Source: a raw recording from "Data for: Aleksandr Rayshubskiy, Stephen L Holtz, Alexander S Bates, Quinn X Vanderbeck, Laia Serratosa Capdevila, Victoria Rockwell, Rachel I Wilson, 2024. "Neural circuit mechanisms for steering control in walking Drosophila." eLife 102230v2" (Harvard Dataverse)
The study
The authors study neural circuits for steering in walking Drosophila. This part of the deposit holds 177 two-photon trials of the central complex, from four experimental and four control flies. Names suggest GCaMP6f in E-PG compass neurons, with pump puffs (presumably ATP) meant to activate P-EN1 neurons through the ATP-gated channel P2X2; all of this is inferred.

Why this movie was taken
It is one control trial, inferred to carry P2X2 without the P-EN1 driver, in a living fly probably tethered on a ball. Top: green is channel 1 (inferred GCaMP6f), magenta the red detector (source unknown). Bottom: green dF/F of the same field, black-red-yellow-white for 0 to 1.8, relative to each pixel's 20th percentile. 250 frames, 0.2421 s each, 0 to 60.5 s. Inferred puffs at 4.4, 12.5, 21.5, 28.7, 36.7, 44.6, 52.7 and 57.3 s; substance, dose and site are not recorded. Each frame averages 3 volumes of 16 planes (nominal 4 µm step), so depths overlap. Smoothed, no motion correction: brain movement can change dF/F, and dim areas can be noisy. Neuropil, orientation and scale are not given; walking is not shown.

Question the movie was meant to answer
Without the P-EN1 driver, does the green signal change over the trial, where, and is any change related in time to the puffs?

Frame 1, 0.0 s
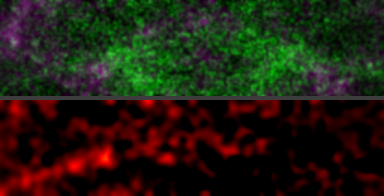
The E-PG neurons, assuming GCaMP6f is in them, form the fly's compass. Each links a wedge of the ellipsoid body to a glomerulus of the protocerebral bridge and also projects to the gall [PMC5440168], and in other work their activity forms one bump in the ellipsoid body and a matching peak in each half of the bridge. P-EN1 neurons receive E-PG input in the bridge and project back to the ellipsoid body with an offset, so their activity during turns moves the bump. Puffed ATP, if that is the agonist, should open P2X2 and depolarize P-EN1 cells only where a driver expresses the channel. Without it, puff-locked calcium changes would point to leaky expression, native purinergic responses, mechanical disturbance or coincident behaviour.

Now, 4.4 s before the first puff, baseline GCaMP signal fills two broad lobes joined by a fainter arc around a dim centre. That suits the ellipsoid body ring, probably seen obliquely with its far side cut off, better than the handlebar-shaped bridge. Calcium is modestly above each pixel's low reference (dF/F peaking near 0.8) in a band along the outer flank of one lobe, with weaker patches elsewhere and little on the opposite side. This may be spontaneous E-PG activity, but the band runs into dim tissue where noise or brain movement could raise dF/F.

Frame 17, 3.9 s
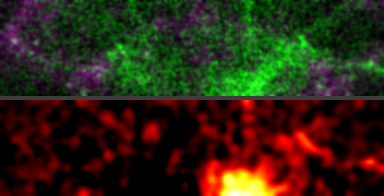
The E-PG neurons, if they carry the GCaMP, become strongly active in one place before any puff: calcium rises near the midline at the field's lower edge by 2.7 s, then grows until dF/F approaches the top of the scale at 3.9 s. GCaMP itself brightens there while the opposite lobe dims, so a real local calcium increase is likely. The patch also shifts from near the midline toward one lobe, as expected if a compass bump moves while neighbouring E-PGs are recruited and others fall silent, perhaps during a turn. The first puff is still 0.5 s away, so neither P2X2 nor agonist is needed to explain it.

A single patch with no partner again favours the ellipsoid body, though the field cuts it off. Thin processes on the outer flank of the active lobe brighten together with the patch. They may be neurites of the same cells, perhaps heading for the gall, where E-PGs also project [PMC5440168]; slight brain movement adds to their flicker. The band seen at the start on the other flank has vanished and remains doubtful.

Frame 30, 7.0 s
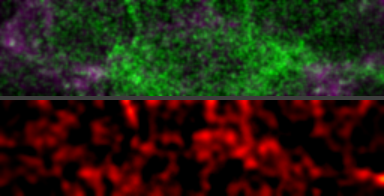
The E-PG neurons in the active patch, if they carry the GCaMP, fall quiet over this interval, with no new calcium rise at the 4.4 s puff. The patch dips slightly at 4.4 s, is strong again at 4.9 s, weakens at 5.3 s and is gone by 6.1 s. GCaMP6f decays within a fraction of a second in other work, so this loss fits firing that stops or moves elsewhere. A weaker focus appears higher in the same lobe at 6.1 s and breaks up by 7.0 s, perhaps the compass bump passing along a ring.

The opposite lobe, dim while the patch was active, brightens as it fades, leaving the two lobes nearly even. That would suit released inhibition, since competing E-PGs suppress one another through other neurons in the compass network, but brain movement could contribute: a thin process emerges above that lobe.

The decline follows the puff by about a second, but a spontaneous bump would also end, so one trial cannot link them.

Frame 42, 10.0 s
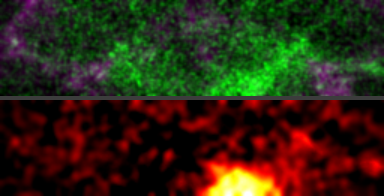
The E-PG compass neurons, if they carry the GCaMP, form a strong local activity patch again, this time far from any puff. The lobes stay nearly even and quiet until 8.0 s. A weak calcium focus appears at the cut-off edge of one lobe at 8.5 s, then near the midline at 9.0 s. By 9.5 s the neurons beside the midline in the other lobe are strongly active, and at 10.0 s their dF/F nears the top of the scale. GCaMP itself brightens there while the first lobe dims, which makes brain movement an unlikely full explanation.

This order fits a compass bump crossing the midline as neighbouring E-PGs are recruited, probably during a turn, although the weak early focus could be separate. The quiet phase may mean the bump lay beyond the field's edge or weakened.

The rise starts over 4 s after the first puff and before the second, supporting spontaneous or behaviour-driven activity and making the earlier post-puff decline less suggestive of a puff effect.

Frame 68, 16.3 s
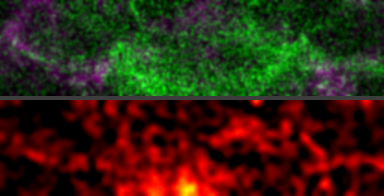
The E-PG neurons, if they carry the GCaMP, lose their strong patch by 10.9 s, well before the 12.5 s puff, and the lobes stay quiet and nearly even through 14.1 s. At 13.1 s, just after the puff, only thin processes stand out above the lobes, which could be slight brain movement, so no prompt puff response is evident.

By 15.3 s the same neurons beside the midline are strongly active again, while the opposite lobe dims. At 16.3 s they have quieted and a weaker focus lies at or across the midline, with a faint arc higher in the original lobe. This resembles a compass bump passing through, now probably in the reverse direction, with competing E-PGs suppressed. The silent gaps could mean it moved beyond the cut-off edge, but intermittent firing of a fixed cell group fits too.

The return comes between 1.6 and 2.8 s after the puff, yet similar episodes arose before puffs, so spontaneous or behaviour-driven activity remains likelier.

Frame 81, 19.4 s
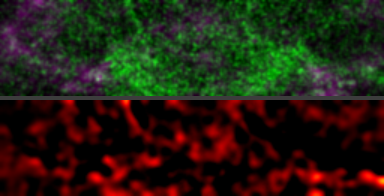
The E-PG neurons, if they carry the GCaMP, carry activity across the midline into the opposite lobe, then a separate group higher in the original lobe takes over before the field falls quiet. At 16.3 s calcium lies across the midline; by 16.5 s it is centred in the opposite lobe, where it stays through 17.0 s while GCaMP itself brightens there. This broad, continuous step fits a compass bump sliding as E-PGs ahead are recruited and those behind are inhibited, probably in the reverse direction to the crossing near 9 s.

The arc higher in the original lobe is present throughout, gathers into a focus from 16.8 s and is the stronger of the two by 17.3 s. It has nearly faded by 18.0 s. Two separated groups are therefore active together for about half a second with no path between them, so this second switch looks more like a jump, probably settled by inhibition between competing E-PGs. Its sharpest part follows a thin process, which may belong to the same cells or be exaggerated by slight brain movement.

Weak, patchy signal through 19.4 s shows no sustained bump in view. The crossing comes about 4 s after one puff and 5 s before the next, giving no evidence of puff locking.

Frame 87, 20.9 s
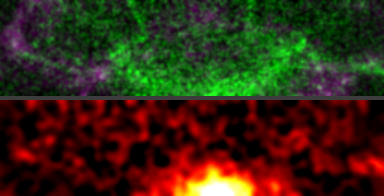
The E-PG neurons, if they carry the GCaMP, pass weak activity from the opposite lobe to the midline and there become strongly active, again before a puff. Diffuse calcium rises slightly in the opposite lobe at about 19.9 to 20.2 s, lies at the cut-off edge by 20.4 s, and is strong across a broad patch spanning the midline by 20.7 s. At 20.9 s it concentrates at the midline and exceeds the dF/F scale, partly because resting signal there is low. This order fits a compass bump sliding in from the opposite lobe, as near 9 s, with mutual excitation probably sharpening the rise and inhibition then narrowing it. The first stage barely exceeds the flicker, so re-forming at the midline remains possible.

GCaMP now bridges the lobes in a continuous arc, favouring a ring such as the ellipsoid body, though it does not exclude the bridge. The magenta landmarks barely move, arguing against sideways brain drift; one lobe thins, so a slight depth shift could contribute.

The rise begins about 1 s before the 21.5 s puff, so that puff did not cause it. Any high signal just after it must be judged against this activity.

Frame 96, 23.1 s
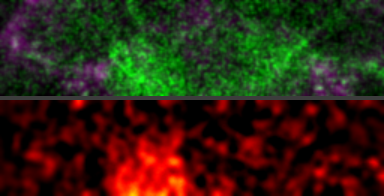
The E-PG neurons, if they carry the GCaMP, keep their activity through the 21.5 s puff and then pass it across the midline. From 20.9 to 21.4 s the patch leans into one lobe, where it stays strong through 21.9 s. By 22.4 s calcium is weaker and spans both sides, and by 22.8 to 23.1 s it lies in the opposite lobe, reaching higher there. GCaMP itself brightens in that lobe while the first dims.

The broad intermediate suggests a compass bump sliding as neighbouring E-PGs are recruited and those behind are inhibited, probably during a turn; overlapping decay and rise in two groups could look similar. The lower dF/F may partly reflect brighter resting signal in the new lobe.

The crossing starts 0.4 to 0.9 s after the puff, so a puff effect is possible, but similar shifts occurred without one, as at 16 s. Thin processes beyond the first lobe brighten by 21.4 s and fade by 22.8 s, in step with the patch. They are therefore probably active neurites of the same E-PGs, perhaps running to the gall, with brain movement a smaller influence.

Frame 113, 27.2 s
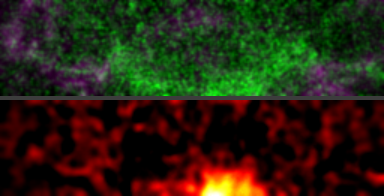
The E-PG neurons, if they carry the GCaMP, let activity in the newly active lobe sink to a low level, then carry it back to the midline and fire strongly there again. The patch weakens from 23.1 to 24.5 s and sits close to background flicker at 25.3 s, though mean calcium in that lobe stays about twice its earlier quiet level. That is slower than GCaMP6f decay alone, so firing probably tapers rather than stops. At 26.5 s diffuse calcium is clear in that lobe again; by 27.0 s it is a low band at the cut-off edge reaching the midline, and by 27.2 s the neurons at the midline and just into the other lobe reach the top of the dF/F scale. GCaMP brightens there too, joining the lobes in an arc again.

This path fits a compass bump sliding back across the midline, as near 9 and 20.5 s, although a jump masked by lingering calcium is possible. Strong near-midline activity has now been seen near 4, 10, 15, 21 and 27 s, whereas puffs come 7 to 9 s apart. Repeated turning or intermittent firing could produce this rhythm; puffs do not pace it. The latest rise precedes the 28.7 s puff by at least 1.5 s.

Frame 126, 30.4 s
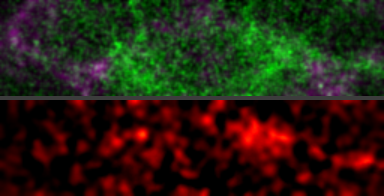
The E-PG neurons near the midline, if they carry the GCaMP, hold strong activity for about 1.5 s up to the puff, fall quiet after it, and are followed by a weaker group higher in the same lobe. The patch broadens and leans further into that lobe by 28.2 s and is slightly weaker at 28.7 s. It is still clearly active at 29.4 s, drops steeply by 29.6 s and is near background by 29.9 s. At 30.4 s a diffuse calcium focus appears higher up, where GCaMP itself brightens while the midline dims, so activity probably moved there.

The lean hints at a compass bump sliding along the ring, but without a visible path between the sites at 29.9 s, it may instead have weakened and re-formed.

A slight sag precedes the 28.7 s puff, but most of the decline follows it. The same order was seen after the first puff, with the higher focus again about 1.7 s after the puff, so some influence is possible. Still, patches at 10 and 17 s faded without a puff, and the 12.5 and 21.5 s puffs had no such sequel, so this is at most a weak hint.

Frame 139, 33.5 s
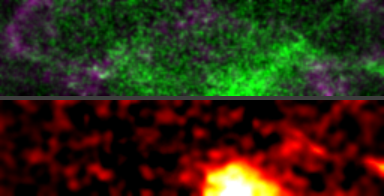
The E-PG neurons, if they carry the GCaMP, bring activity back across the midline, this time along a visible path. The weak focus from 30.4 s sinks into flicker by 31.3 s. At 32.1 s calcium is diffusely raised in the opposite lobe; it shifts to the cut-off edge by 32.6 s, strengthens across the midline by 33.0 s, and at 33.5 s exceeds the dF/F scale in the first lobe. GCaMP itself brightens there while the opposite lobe dims.

This sequence fits a compass bump sliding as E-PGs ahead are recruited and those behind are inhibited, with a slow entry and a fast final rise. With the earlier lean and climb in the first lobe, the bump may have circled a ring, perhaps during sustained turning, but signal at 30.9 to 31.3 s is too weak to trace the far side.

The rise starts over 3 s after the 28.7 s puff and peaks 3 s before the next, continuing the roughly 6 s recurrence without puff pacing.

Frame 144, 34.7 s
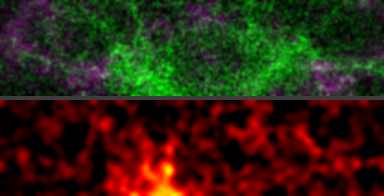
The E-PG neurons, if they carry the GCaMP, hold strong activity in the first lobe for nearly a second, then pass it back across the midline. The patch stays near the top of the dF/F scale through 34.3 s, while its edge spreads toward the midline from 34.0 s. At 34.5 s calcium is weaker and spans both sides, and by 34.7 s it is centred in the opposite lobe, where GCaMP itself brightens as the first lobe dims.

This fits a compass bump pausing, then reversing, perhaps as the fly turns the other way. E-PGs ahead are recruited while inhibition probably silences those behind; the broad intermediate could also be one group's fading calcium overlapping another's rise. The reversal makes the continuous circling I suggested earlier less likely.

A similar crossing followed the 21.5 s puff, but this one begins over 5 s after a puff and 2 s before the next, so such crossings need no puff.

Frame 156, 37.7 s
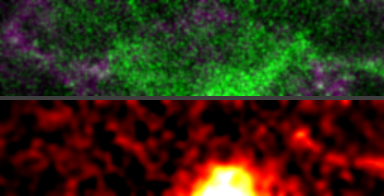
The E-PG neurons, if they carry the GCaMP, let activity drift outward and weaken in the opposite lobe, then bring it back to fire strongly near the midline just after a puff. The patch moves away from the midline and weakens from 34.7 to 35.7 s, leaving faint, diffuse calcium that is still present in that lobe at 36.2 to 36.7 s. By 36.9 s it reaches along the cut-off edge to the midline, by 37.2 s a focus lies at the midline, leaning into the first lobe, and at 37.7 s it exceeds the dF/F scale while GCaMP itself brightens there.

This fits a compass bump that lingered weakly in the opposite lobe and slid back, much as near 27 and 32 to 33 s, with mutual excitation and inhibition probably sharpening the final rise.

The strong rise begins within about 0.5 s of the 36.7 s puff, the closest match so far. Leaky channel expression, native purinergic responses, mechanical disturbance or a startled turn could explain it, but the same path was taken without puffs, so coincidence remains likely. It comes only 4 s after the previous peak, making the roughly 6 s rhythm I described less regular.

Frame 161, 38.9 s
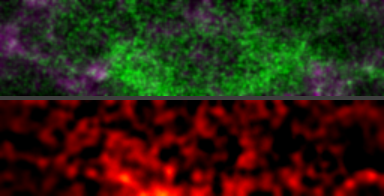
The E-PG neurons, if they carry the GCaMP, let the strong patch collapse and pass weaker activity back across the midline. Calcium leans slightly further into the first lobe at 37.9 s, then falls to about half the dF/F scale by 38.4 s, when it forms a low, broad band spanning both sides. By 38.6 to 38.9 s it is weak and centred in the opposite lobe, where GCaMP itself brightens as the first lobe dims.

This resembles the crossings near 16, 22 and 34 s, with a compass bump probably sliding as E-PGs ahead are recruited and those behind are inhibited. The loss is fast enough that one group's decaying calcium could simply overlap a weaker rise in another. Brighter resting signal in the opposite lobe also lowers dF/F there.

The crossing starts about 1.5 s after the 36.7 s puff. The one near 34 s began over 5 s after its puff, so no fixed delay links them. A flank process beside the first lobe brightens with the strong patch and fades with it, so it probably belongs to the same active cells.

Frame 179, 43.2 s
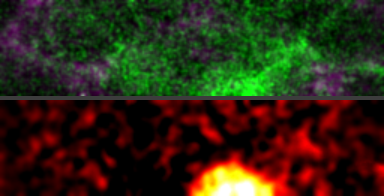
The E-PG neurons, if they carry the GCaMP, stay nearly silent for about 3 s, then fire strongly near the midline without a puff. Weak activity in the opposite lobe is lost in flicker by 39.6 to 40.3 s. A faint, diffuse rise there at 41.1 s sits nearer the cut-off edge at 41.8 s and is gone by 42.5 s, when the field is at its quietest. A weak patch appears just inside the first lobe at 43.0 s, and by 43.2 s neurons from the midline into that lobe exceed the dF/F scale. GCaMP itself brightens there while the opposite lobe dims.

The faint edge signal near 42 s coincides with the largest brief brain shift of the trial, so it is weak evidence for a compass bump drifting out across the edge. No crossing from the opposite lobe is seen this time. Re-formation in place, or entry from beyond the edge, fits better, with mutual excitation making the onset fast and inhibition quieting the opposite lobe.

The rise starts between 42.5 and 43.0 s, about 6 s after the last puff and over 1 s before the next. That makes coincidence likelier for the similar rise near the 36.7 s puff.

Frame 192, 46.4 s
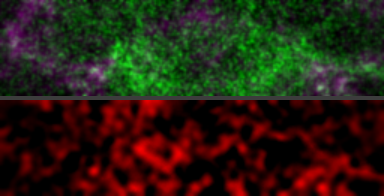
The E-PG neurons near the midline, if they carry the GCaMP, stop firing strongly before the puff and fall quiet through it. Their patch still exceeds the dF/F scale at 43.7 s, but by 44.2 s it has shrunk, with a low fringe reaching across the midline. At 44.7 s only weak calcium is left in place, and by 45.4 s it is gone.

The fringe hints at a compass bump starting to slide across, as in earlier crossings, but no clear focus forms in the opposite lobe. A faint rise at its cut-off edge at 45.4 s and a diffuse one higher at 46.4 s barely exceed the flicker. GCaMP itself recovers in that lobe until the two are nearly even, perhaps as competing E-PGs are released from inhibition. The bump probably weakened or left view.

The decline begins at least 0.4 s before the 44.6 s puff, so that puff did not start it, and no strong rise follows within 1.8 s. This contrasts with the rise just after the 36.7 s puff, again favouring coincidence there.

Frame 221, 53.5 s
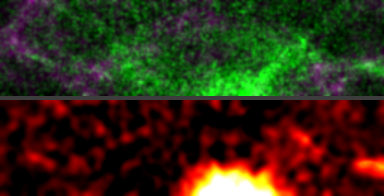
The E-PG neurons, if they carry the GCaMP, carry activity from the opposite lobe to the midline, back, and then into the first lobe. The faint rise of 46.4 s dies away by 47.0 s, but calcium builds again in the opposite lobe from about 47.2 to 47.9 s, reaches across the cut-off edge at 48.1 s, and is strong at the midline by 48.6 to 48.8 s, where GCaMP itself joins the lobes in an arc. It then slides back, lying in the opposite lobe by 50.1 s, and is diffuse at 51.0 s. It regathers there by 52.2 s, spreads along the edge to the midline by 52.7 s, and at 53.5 s neurons from the midline into the first lobe exceed the dF/F scale while the opposite lobe dims.

This suits a compass bump swinging back and forth along a nearly continuous path, perhaps with alternating turns.

The strong part of the last surge follows the 52.7 s puff, so a puff effect is possible. But calcium had already regathered in the opposite lobe about 0.5 s before and was at the edge by the time of the puff, and the previous surge began over 3 s after one. A flank process flares with the patch, probably as part of the same active cells.

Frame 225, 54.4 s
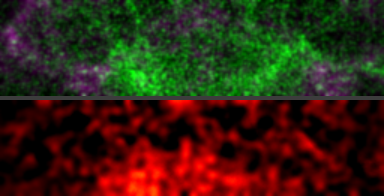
The E-PG neurons, if they carry the GCaMP, hold the first lobe's activity for about half a second, then hand a weaker signal quickly across the midline. The patch stays above the dF/F scale and edges further into the first lobe through 53.9 s. By 54.2 s it has shrunk while low calcium spreads across the midline, and by 54.4 s only a diffuse rise remains, centred in the opposite lobe. GCaMP itself brightens there as the first lobe dims.

The collapse is about as fast as GCaMP6f can decay, so the first group probably stopped firing abruptly, perhaps silenced by inhibition as the compass bump moved. A slide or a jump masked by lingering calcium fits equally well.

This resembles the sequence near 38 s, including the outward lean beforehand. Both crossings start roughly 1.5 s after a puff, but both also start 1 to 1.5 s after their own surge began. The crossings near 16, 34.5 and 49 s kept much the same interval from their surges, far from any puff. The delay is therefore probably set by how long each surge lasts, not by the puff.

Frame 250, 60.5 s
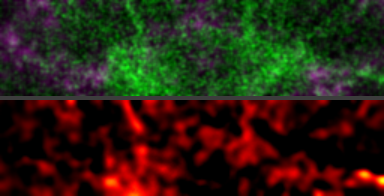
The E-PG neurons, if they carry the GCaMP, go quiet, fire strongly around the midline, then pass weaker activity back across. Diffuse calcium in the opposite lobe is mostly lost by 55.4 to 56.4 s. A faint focus at the midline's cut-off edge is already present at 57.1 s and becomes strong by 58.3 s. From 58.8 to 59.3 s the patch spans both sides of the midline, then gathers in the first lobe at 59.5 s, where GCaMP itself brightens. At 59.8 s weaker calcium spans both sides again, and by 60.0 to 60.5 s the first lobe is quiet and weak activity sits in the opposite one. This fits a compass bump wavering across the midline and then sliding back. The flank process bright at 60.5 s flares without the patch and with a small brain shift, so it is probably movement.

The faint focus slightly precedes the 57.3 s puff, so that puff did not start it, though it could have strengthened the surge. The return crossing comes 2.2 to 3.2 s after it, so no fixed delay follows a puff. Across the trial, similar surges arose before, after and far from puffs, so spontaneous or turning-related compass activity explains them best, though one trial cannot exclude a weak puff effect.

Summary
The E-PG neurons, if they carry the GCaMP, behave like a compass network. In other work, mutual excitation sustains one activity bump, inhibition suppresses competing E-PGs, and P-EN1 input shifts it during turns. Here calcium surged eleven times in one compact group near the midline (about 4, 10, 15, 21, 27, 33, 38, 43, 49, 53 and 59 s), with quiet spells between surges, as at 19.4 and 42.5 s. Most surges followed an out-and-back path. Weak activity in the opposite lobe reached the midline before several of them (clearest near 20.5, 27, 32–33, 37, 48 and 52.5 s), and activity passed back into that lobe about 1 to 2 s after onset near 16, 22–23, 34.5, 38.5, 49–50 and 54 s, and more weakly at 60 s. Broad intermediates suggest sliding, although decay in one group could overlap a rise in another. At 6, 17 and 30 s a separate focus appeared higher in the first lobe, and the 43 s surge simply faded. GCaMP usually dimmed in one lobe as it brightened in the other, and the patch did not follow the small brain shifts, favouring competition between groups over movement. Thin flank processes brightened with the patch, probably as neurites of the same cells. One unpaired patch, a dim centre and arcs joining the lobes favour the ellipsoid body ring, but the field is cut off and anatomy is unconfirmed.

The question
Yes, the signal changes strongly, mainly near the midline and across the two lobes, but it shows no consistent timing to the puffs. Surges at 3.9, 10.0, 20.9, 27.2, 33.5 and 43.2 s arose before a puff or seconds after one. Averaged over the eight puffs, calcium in the near-midline group 1, 2 or 3 s after a puff changed no more than at arbitrarily shifted times. Strong rises began within about 0.6 s after the 36.7, 52.7 and 57.3 s puffs, slightly more often than chance predicts, but weak activity was already in the opposite lobe or at the edge before each. In a second trial of the same fly, none of eight puffs was followed that soon by a surge. Crossings about 1.5 s after two puffs kept much the same interval from their surges as unpuffed ones. Activity fell mostly after the 4.4 and 28.7 s puffs, but clearly before the 44.6 s puff. The movie answers partly: change and place are clear, but eight puffs over fluctuating activity, with delivery and walking unknown, cannot exclude a weak puff response.

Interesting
1. Strong activity returns near the midline every 4 to 6.5 s (mean 5.5 s), and the same group surged every 3 to 6.5 s in the second trial. This could reflect repeated turning, with the bump swinging back and forth, or intermittent firing at one heading. The repeated out-and-back path argues against steady circling. Brain shifts were slightly larger around surge onsets, which might reflect the fly moving, but this is a weak hint. The recurrence is fairly certain, its cause is not. Imaging the whole structure with ball rotation, then comparing bump position with heading, would separate these.

2. The near-midline surges are stronger than activity in the opposite lobe, in dF/F and by about twofold in the GCaMP signal itself. Brighter resting signal in that lobe therefore cannot be the whole reason. Stronger E-PG firing or uneven averaging over depth remain. I am fairly sure of the difference, not of its biological meaning. A calcium-independent reference and single-plane imaging would test it.

3. Activity appears to slide across the midline in most transitions, but at 17 s a higher focus in the first lobe took over while the opposite lobe was still active, more like a jump. This may reflect turning input versus competition between E-PG groups. Confidence is low, because it was clear only once and follows a thin process. Faster whole-ring imaging, with ring-neuron inhibition or P-EN1 silenced, could test whether the two transitions use different circuits.

